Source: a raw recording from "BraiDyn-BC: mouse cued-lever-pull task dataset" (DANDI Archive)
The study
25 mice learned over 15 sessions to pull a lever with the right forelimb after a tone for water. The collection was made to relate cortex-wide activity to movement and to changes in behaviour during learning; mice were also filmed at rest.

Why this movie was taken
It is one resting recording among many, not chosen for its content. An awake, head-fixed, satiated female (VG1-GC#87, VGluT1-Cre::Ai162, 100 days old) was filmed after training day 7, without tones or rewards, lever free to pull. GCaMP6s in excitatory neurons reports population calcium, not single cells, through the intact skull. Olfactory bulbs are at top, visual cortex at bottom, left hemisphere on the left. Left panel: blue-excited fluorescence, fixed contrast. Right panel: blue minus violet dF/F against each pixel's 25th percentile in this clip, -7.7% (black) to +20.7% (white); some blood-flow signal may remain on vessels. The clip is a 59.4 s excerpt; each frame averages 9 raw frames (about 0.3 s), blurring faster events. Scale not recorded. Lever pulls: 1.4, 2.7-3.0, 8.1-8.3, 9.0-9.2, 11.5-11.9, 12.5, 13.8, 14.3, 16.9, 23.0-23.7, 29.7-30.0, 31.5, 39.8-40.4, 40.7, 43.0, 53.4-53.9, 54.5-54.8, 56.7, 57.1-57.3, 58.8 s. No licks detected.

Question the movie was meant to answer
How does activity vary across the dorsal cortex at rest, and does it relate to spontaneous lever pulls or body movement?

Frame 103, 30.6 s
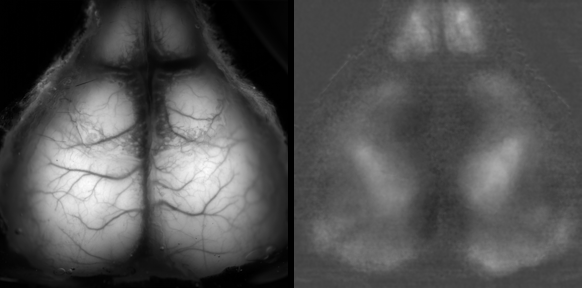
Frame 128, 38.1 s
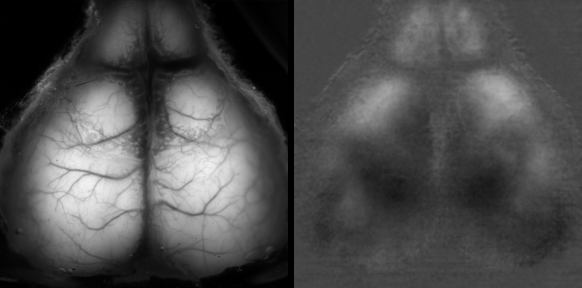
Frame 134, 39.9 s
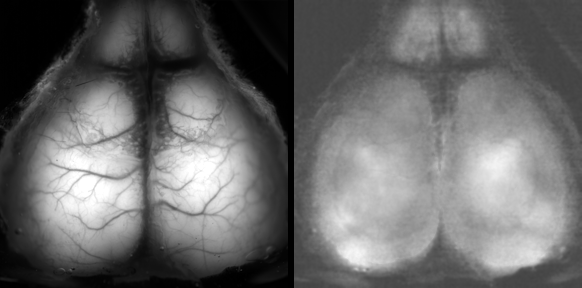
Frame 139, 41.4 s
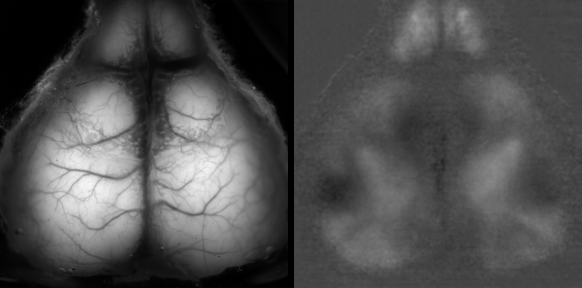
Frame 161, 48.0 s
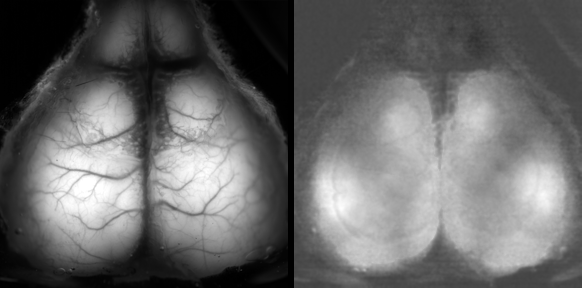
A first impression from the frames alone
Anterolateral frontal cortex drops, then rebounds within one to three frames, as limb cortex wanes. Frames: near 30.0-30.6, 40.5-41.4 and 55.2-55.5 s, anterolateral frontal cortex falls below baseline during or just after limb activation. It then returns slightly above baseline while limb cortex fades and medial frontal cortex stays low. A similar drop and rebound at 48.6-48.9 s has little limb recruitment and no pull. Inference: this may be a face/mouth cortical module released from transient inhibition or from loss of thalamic drive, and separable from the limb response. The rebound sometimes lasts a single 0.3 s frame, so its true shape is unknown.

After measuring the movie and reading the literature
Frontal edge dips after limb activity, without special rebound
In one resting mouse the front outer rim of the cortex dipped after 9 of 11 bursts of limb-area activity, along with some other areas, and its later brightening was no larger than its ordinary fluctuations.

Three things could not be tested: the 30 Hz traces, the real violet channel and facial movement. Within those limits, half of the first reader's observation stands.

The half that stands is a dip. After 9 of 11 peaks of limb-cortex activity the anterolateral frontal cortex fell below its 25th percentile, deeper than at any of 183 shifted alignments. Both hemispheres agree (r=0.994), it survives in blue light alone and small ROI shifts, and head motion is at most 0.05 px. It weakens to p=0.055 for the seven largest peaks. It is also less particular than described: medial frontal and barrel cortex dip after the same peaks, whereas visual cortex does not. The event near 48.6 s, offered as having little limb recruitment, follows a limb peak.

The half that fails is the rebound. The anterolateral signal afterwards reaches 9.1%, against 9.9% at shifted times, and exceeds chance in 0 of 6 movies. Bumps of one frame occur 24 times in the minute. Two comparisons favoured a rebound: amplitude at bout ends, and a larger rise over all minima after limb activity. Dips of low depth recover alike with or without limb activity, so I attribute those to depth; only five such dips lack limb activity.

In this clip the anterolateral region falls as body movement rises (r=-0.55), opposite to limb, visual and olfactory areas, and much of the sequence lies along one recurring spatial mode on top of a near-global one. I infer that ongoing frontal activity is reduced around movement and then resumes. This is not a rule of the dataset: the relation to movement is negative in one other resting mouse, absent in the second, and positive in all three task movies, including two of this same mouse. The dip repeats only in one of those, from the same mouse (4 of 5 peaks, p=0.044, and fragile to ROI placement), and not in either other resting mouse. A general trough after broad activity, or unseen face movement, remains possible. Inhibition and loss of thalamic drive are untested.

Averaging nine frames could hide a brief rebound, and the percentile reference exaggerates 'below' and 'above' baseline.

The paper, in the passages read, describes pull-aligned task traces with fast recovery of secondary motor cortex, not this. The nearest result is a slight negative coupling of lateral motor cortex to pupil in voltage imaging; orofacial deactivation after learned cues is also known. What is left as new is a movement-locked dip in one animal. All resting sessions at 30 Hz with face video would settle it.

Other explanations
(1) A general trough after a broad activity peak, not specific to AL: about 20%. For: MF and barrel dip too, and a near-global mode holds 63% of variance. Against: visual cortex does not dip beyond chance, and AL is already low while LIMB is high.
(2) Changed orofacial or postural movement before and after limb movement: about 15%. For: the bright AL band at 31.2-31.5 s is spatially distinct. Untested: no face or jaw video; no licks listed.
(3) True release/rebound of a face/mouth module: about 5%. For: AL brightens while MF stays low at 30.6-31.2 and 41.4 s, plus the bout-end amplitude and the all-minima comparison. Against: level after limb peaks is not above shifted times in any of 6 movies.
(4) Blood-flow subtraction or motion: about 3%. Blue alone shows the dip; implied violet is slow; motion at most 0.05 px, though AL correlates 0.31 with that tiny vertical shift. Correction enlarges LIMB: implied violet reaches -8% there.
(5) Display reference: 'below baseline' means below the clip's 25th percentile and 'slightly above' is still below AL's median of 4.9. Certain as a wording problem; does not create the dip.

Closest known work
PMC11209646 (opened at passages), nearest: wide-field voltage imaging of spontaneously behaving mice; pupil correlates positively across sensory-motor and visual cortex and slightly negatively in more lateral motor cortex. Same: opposite sign of lateral motor cortex with arousal. Differs: voltage, correlation maps, lateral ROI not significantly different from the comparison, no event sequence. What is left as new: only the event-locked dip after limb peaks (9 of 11) in one mouse.
PMC8285666 (opened at passages): transient tongue/jaw sensorimotor deactivation after a learned whisker cue, causally tied to withholding licks. Differs: cue-evoked and learned.
PMC10120783 (opened at passages): anterior M2 activation rises at spontaneous locomotion stop and stays raised after. Differs: locomotion; no preceding drop in passages read.
PMC12871110 (opened at passages): cortical motifs at rest around forepaw movement; no matching dip found in passages read.
PMC10238096 (opened at passages): cholinergic and noradrenergic axon activity follows movement bouts; possible mechanism only.
PMC10255067 (abstract only): ALM interneurons in licking and forelimb movement; single units.

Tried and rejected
Duplicates (none) and saturation (under 0.3%). Blue-only and implied violet traces. Motion. Limb events chosen several ways, against circular shifts; many tests were run without multiple-comparison correction. The bout-end rebound amplitude was set aside because deeper dips inflate amplitude and the other definitions do not reproduce it. My first reading, a general movement-state switch at 80%, was narrowed after the load sensor test in all six movies reversed sign in task. Positive post-limb lag: at most +0.17 at 1.8 s after mean subtraction. Other-mouse ROIs were placed by eye, not atlas, so a missed dip there is possible.
Processing: 9-frame averaging cannot make a multi-frame dip but can shorten, merge or hide a fast rebound and makes single-frame bumps ambiguous; the 25th-percentile reference sets what looks 'below baseline'; violet subtraction changes amplitudes; a 59 s excerpt gives few events.

